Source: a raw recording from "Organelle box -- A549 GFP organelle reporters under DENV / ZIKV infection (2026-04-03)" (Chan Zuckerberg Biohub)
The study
Live human A549 lung adenocarcinoma cells, each well carrying one GFP-tagged organelle marker, were imaged in 3D every 6 h on a spinning-disk confocal, with dengue virus, with Zika virus, or uninfected (two wells).

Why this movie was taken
It is one field of many in a collection recording organelles over time under infection, and was not chosen for what it shows. This is well C5, given dengue virus; dose is not stated. Left panel: GFP-tagged GOLGA2, a Golgi apparatus marker, as a maximum projection that may not span the whole cell depth, shown with gamma 0.7 and fixed contrast; the brightest parts can saturate. Right panel: label-free phase of the same field, one plane, reconstructed from brightfield. No channel reports which cells are infected. There are four frames, at 0, 6, 12 and 18 h after the first; filming began a few hours after virus was added. Scale 0.352 µm per pixel. Cells can move, divide or detach unseen between frames, and bleaching, drift and focus are uncorrected. The archive's virtual-stain channels are not shown.

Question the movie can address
Do the Golgi marker's distribution and brightness, and the cells' shape and number, change or stay the same over 18 h in the dengue virus well?

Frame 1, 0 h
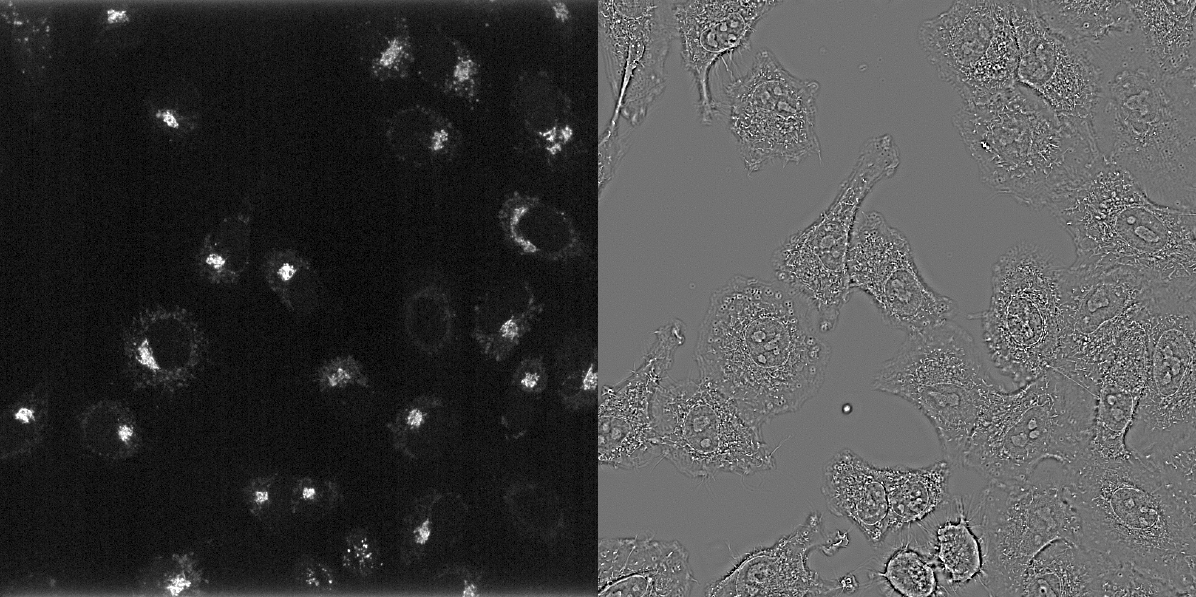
GOLGA2 (GM130) is a matrix protein on the cis-Golgi, where cargo arrives from the ER. It helps tether incoming vesicles and organise the stacks, which dynein and microtubules normally gather into a ribbon near the centrosome. Dengue depends on this route: in other work, it replicates on remodelled ER membranes, buds into the ER, and matures as virions pass through the Golgi, where furin cleaves prM. The experiment asks whether Golgi organisation and cell health hold up as infection proceeds.

A few hours after virus addition, most A549 cells keep an intact-looking Golgi, with GOLGA2 concentrated in one compact cluster beside the nucleus; in one cell it curves along the nuclear edge as a crescent. A few cells show only a faint perinuclear halo, perhaps from low tag expression or a Golgi outside the projected depth. The cells are mostly flat and spread, with clear nuclei and nucleoli, in a subconfluent layer with open space to migrate or divide into.

Two adjoining rounded cells near the lower edge carry scattered GOLGA2 puncta. They are probably daughters rebuilding Golgi ribbons after mitosis, though stress could look similar. Nothing here identifies infected cells, so this is an early reference state rather than an uninfected baseline.

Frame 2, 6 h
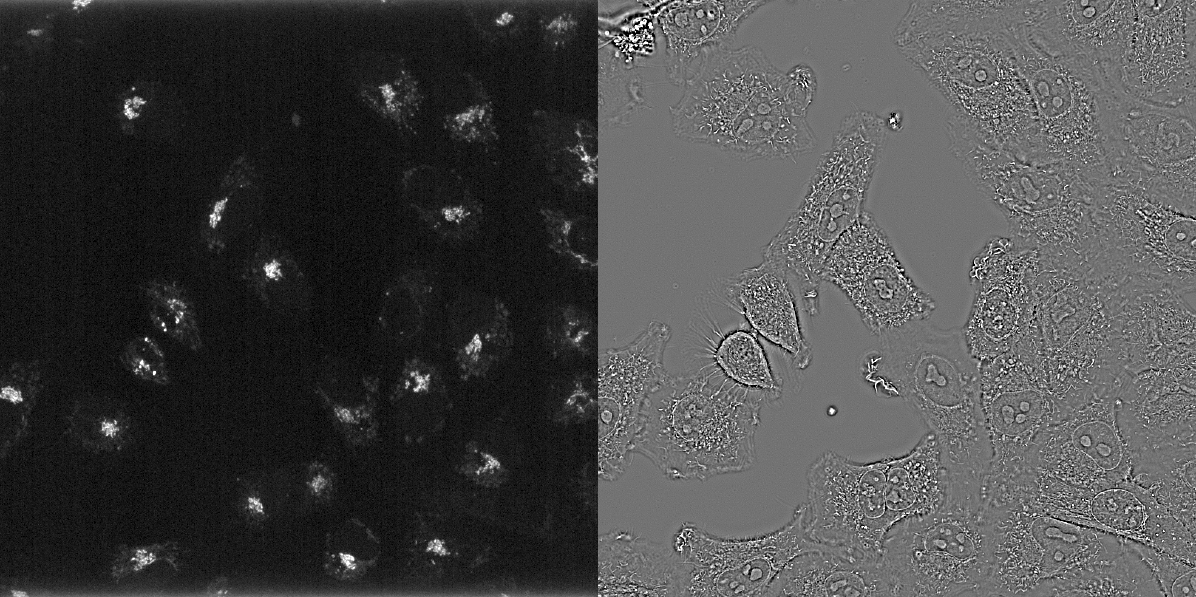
The A549 cells keep dividing and mostly keep their Golgi beside the nucleus, so infection, if established here, has not broken down the ribbon across the population by 6 h. The large flat cell left of centre has been replaced by two small, thick neighbours, one still anchored by fine retraction fibres. They are probably its daughters, because mitotic cells round up and leave such fibres behind. Their GOLGA2 lies in several patches, fitting Golgi fragments that are regathering along microtubules after mitosis. The rounded pair near the lower edge is no longer visible as such, and flat cells occupy that area, which favours division over stress.

Elsewhere GOLGA2 remains perinuclear, slightly dimmer at its peaks, as also happens in uninfected wells, so bleaching could explain it. Some clusters are looser or drawn into strands. Two of the loose ones were already so at 0 h, yet the typical cluster has widened a little, its spread rising from about 2.1 to 2.4 µm. That is too small a change to be sure of from this field alone. The faint-halo cell persists with a few puncta, favouring low expression. A shrunken, granular mass at the upper left may be a dying cell, but its cause is unknown.

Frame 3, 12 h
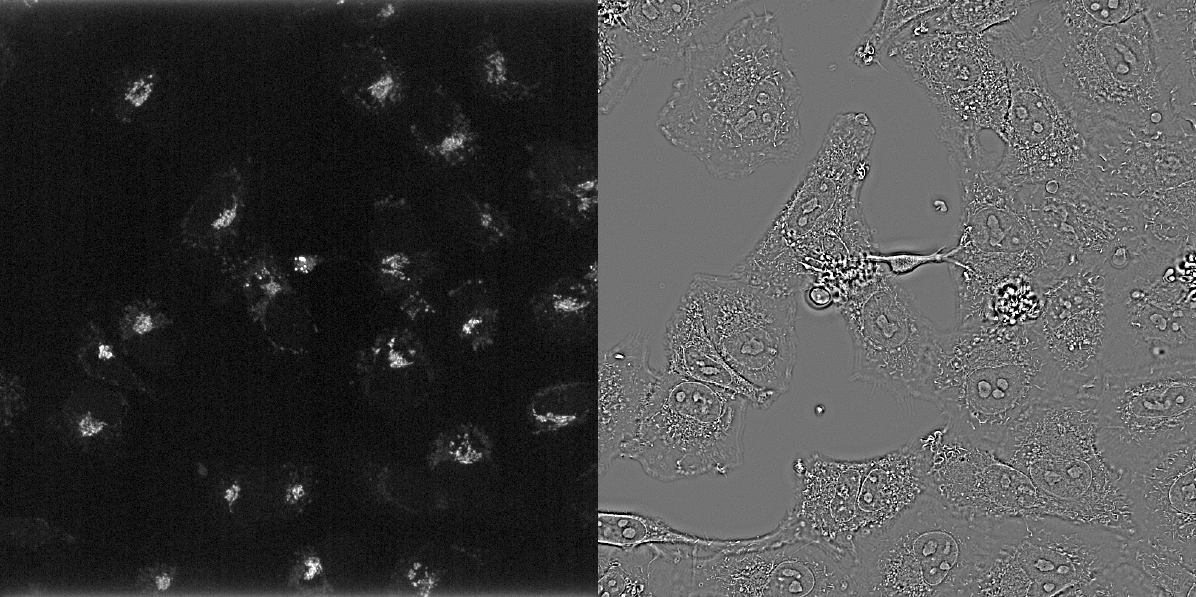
The Golgi is loosening in many living A549 cells while signs of death multiply in a few. Most cells still hold GOLGA2 beside the nucleus, but more clusters are open and granular. Among cells without signs of death or recent division, the typical cluster spread reaches about 2.7 µm, from 2.1 µm at 0 h, while uninfected wells stay near 2.0 µm. Spread-out ribbons can accompany Golgi stress: in Vero and BHK-21 cells, dengue disperses GM130 by 48 h [PMC8648732]. A sparser layer could also contribute. The two small daughters run the other way: they have flattened and each has a more compact cluster, supporting ribbon reassembly after mitosis.

Near the centre, a cell that cannot be traced back with certainty is now a thin, dense strand spanning the gap, and its GOLGA2 sits in bright, rounded blobs. The Golgi has probably collapsed or vesiculated in a shrinking cell. Coarse granular masses lie beside it, among the cells to its right and at the right edge. The middle mass overlaps scattered GOLGA2 puncta, close to where the faint-halo cell lay, so that cell may be dying. In apoptosis, caspases cut several golgins [PMC4635215], which can help disperse the ribbon.

Dengue can kill cells, but granular masses occur occasionally in uninfected wells too; with no infection marker, these few cells cannot decide it.

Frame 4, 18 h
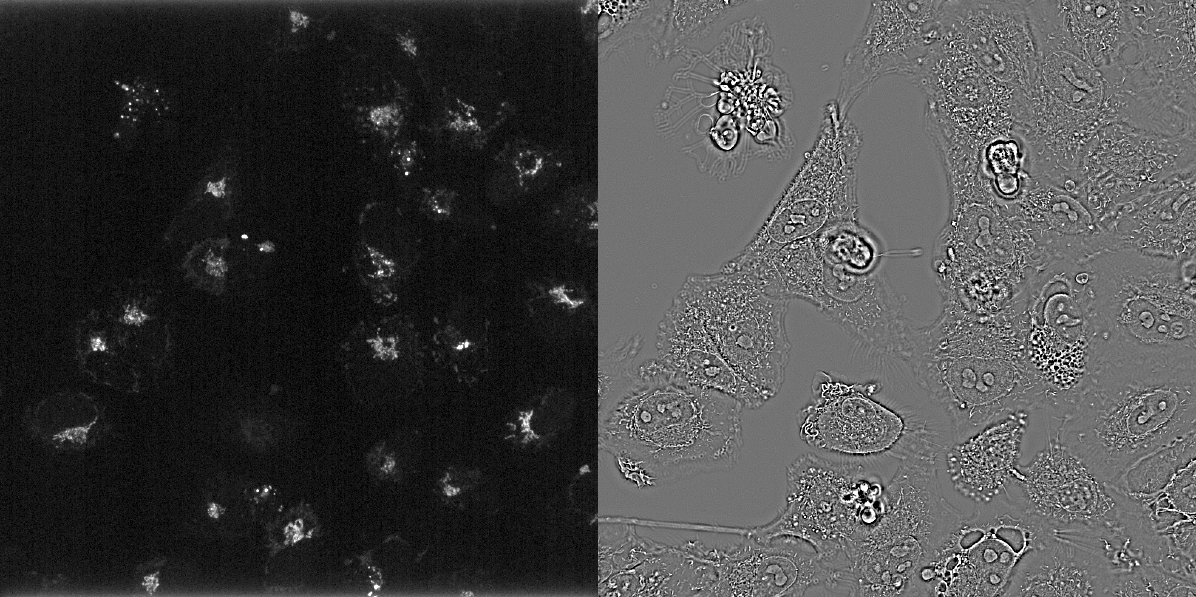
Cell death spreads to more A549 cells over this interval, and most survivors keep a perinuclear but loosened Golgi. The clearest death is the upper-left cell, flat with a gathered GOLGA2 cluster at 12 h. It has contracted into a heap of blebs among retraction fibres, its GOLGA2 scattered as separate puncta. This fits apoptosis, in which actomyosin drives blebbing while caspases cut golgins, though six-hour spacing hides which came first. At lower centre, one of two adjoining cells has probably died: refractile blebs with GOLGA2 puncta lie where its flat body was, while its partner keeps a compact cluster. The thin strand cell has probably collapsed into the dense rounded body over its neighbours, with a few bright GOLGA2 spots. Another refractile cluster, upper right, also coincides with puncta.

Division has not stopped. At lower right, two thick cells joined by a short bridge are probably new daughters.

Two other cells contain large vacuoles pressed against the nucleus and foamy cytoplasm. Swollen ER or endosomes could produce these; flavivirus infection or general stress are possible causes.

Survivors' clusters are open, branching or crescent-shaped, with a typical spread near 2.8 µm, against about 2.0 µm in uninfected wells. Their peaks are about a quarter dimmer than at 0 h, but uninfected cells dim similarly, so bleaching could explain that. Full dispersal accompanies apparent death; loosening is wider and fits a Golgi stress response, without proving dengue caused it.

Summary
GOLGA2 helps hold the cis-Golgi together and receive cargo from the ER, while dynein and microtubules gather the stacks near the centrosome. Dengue virions use this route to mature. At 0 h most A549 cells kept compact perinuclear GOLGA2. Between 0 and 6 h, a large flat cell left of centre was replaced by two small neighbours with patchy GOLGA2. These were probably daughters, and by 12 h they had flattened and their clusters had tightened, fitting Golgi reassembly after mitosis. Meanwhile the Golgi loosened across many living cells, staying perinuclear but becoming more open and branched. Signs of death, limited to one possible dying cell at 6 h, multiplied from 12 h: one cell was a thin strand with blob-like GOLGA2, and granular masses lay nearby. By 18 h the upper-left cell had become a heap of blebs with scattered puncta, probably by apoptosis, and one of the adjoining lower-centre cells had probably died too. Two cells held large vacuoles, while a bridged pair suggested division continued. Full dispersal mainly accompanied division or apparent death; partial loosening was broader.

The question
The movie answers this partly. GOLGA2 stays perinuclear in most survivors, but its distribution changes: the typical cluster spread rises from about 2.1 to 2.4, 2.7 and 2.8 µm at 0, 6, 12 and 18 h. Two other fields of this dengue well also end wider than they began, less strongly in one, while three fields from two uninfected wells stay near 1.9 to 2.2 µm. Peak brightness falls by about a quarter here and by a similar amount in the uninfected fields, so the dimming is not specific to the dengue well. Shape changes clearly in a minority: rounding and spreading around division, then shrinkage, blebbing and vacuolation. The number of measurable Golgi clusters in intact cells stays at about 19 here, whereas clusters increase by about two-thirds or more in the uninfected fields, whose layers nearly close. This fits death or slower growth offsetting division, though movement across the field edge prevents a true cell count. One dengue well, no infection marker and a sparser layer mean that infection is a likely but unproven cause.

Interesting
1. Golgi loosening begins in flat, living cells before most of the visible deaths. It may be an early Golgi stress response: in Vero and BHK-21 cells, dengue infection disperses GM130, and secreted viral NS1 alone can do so [PMC8648732]. Staining for NS1 and TFE3 in the same cells, at matched density across several wells, would test it.

2. Two cells at 18 h contain large vacuoles that indent the nucleus, yet the one at the right still has a compact GOLGA2 focus amid fainter fragments. Vacuolation may therefore not require full Golgi dispersal. Similar foamy cells occur in another field of this well and were not seen in three uninfected fields at 18 h. Their origin is unknown; ER and endolysosomal markers with viral NS3 or envelope staining would test it.

3. The adjoining pair at lower centre has neighbouring nuclei with GOLGA2 on their outer sides at 6 and 12 h. They may be sisters with mirror-image polarity, yet by 18 h only one keeps a compact cluster and the other has probably died. Confidence is low from one pair; lineage tracking with a centrosome marker would test whether sisters share polarity and fate.

4. Dense bodies lie on or within living cells at 18 h, notably at the centre, where a nucleus is visible just below. Neighbours may be engulfing dying cells; simple overlap is equally plausible. Membrane labelling in 3D at minute intervals, with a pH-sensitive dye, would distinguish these.

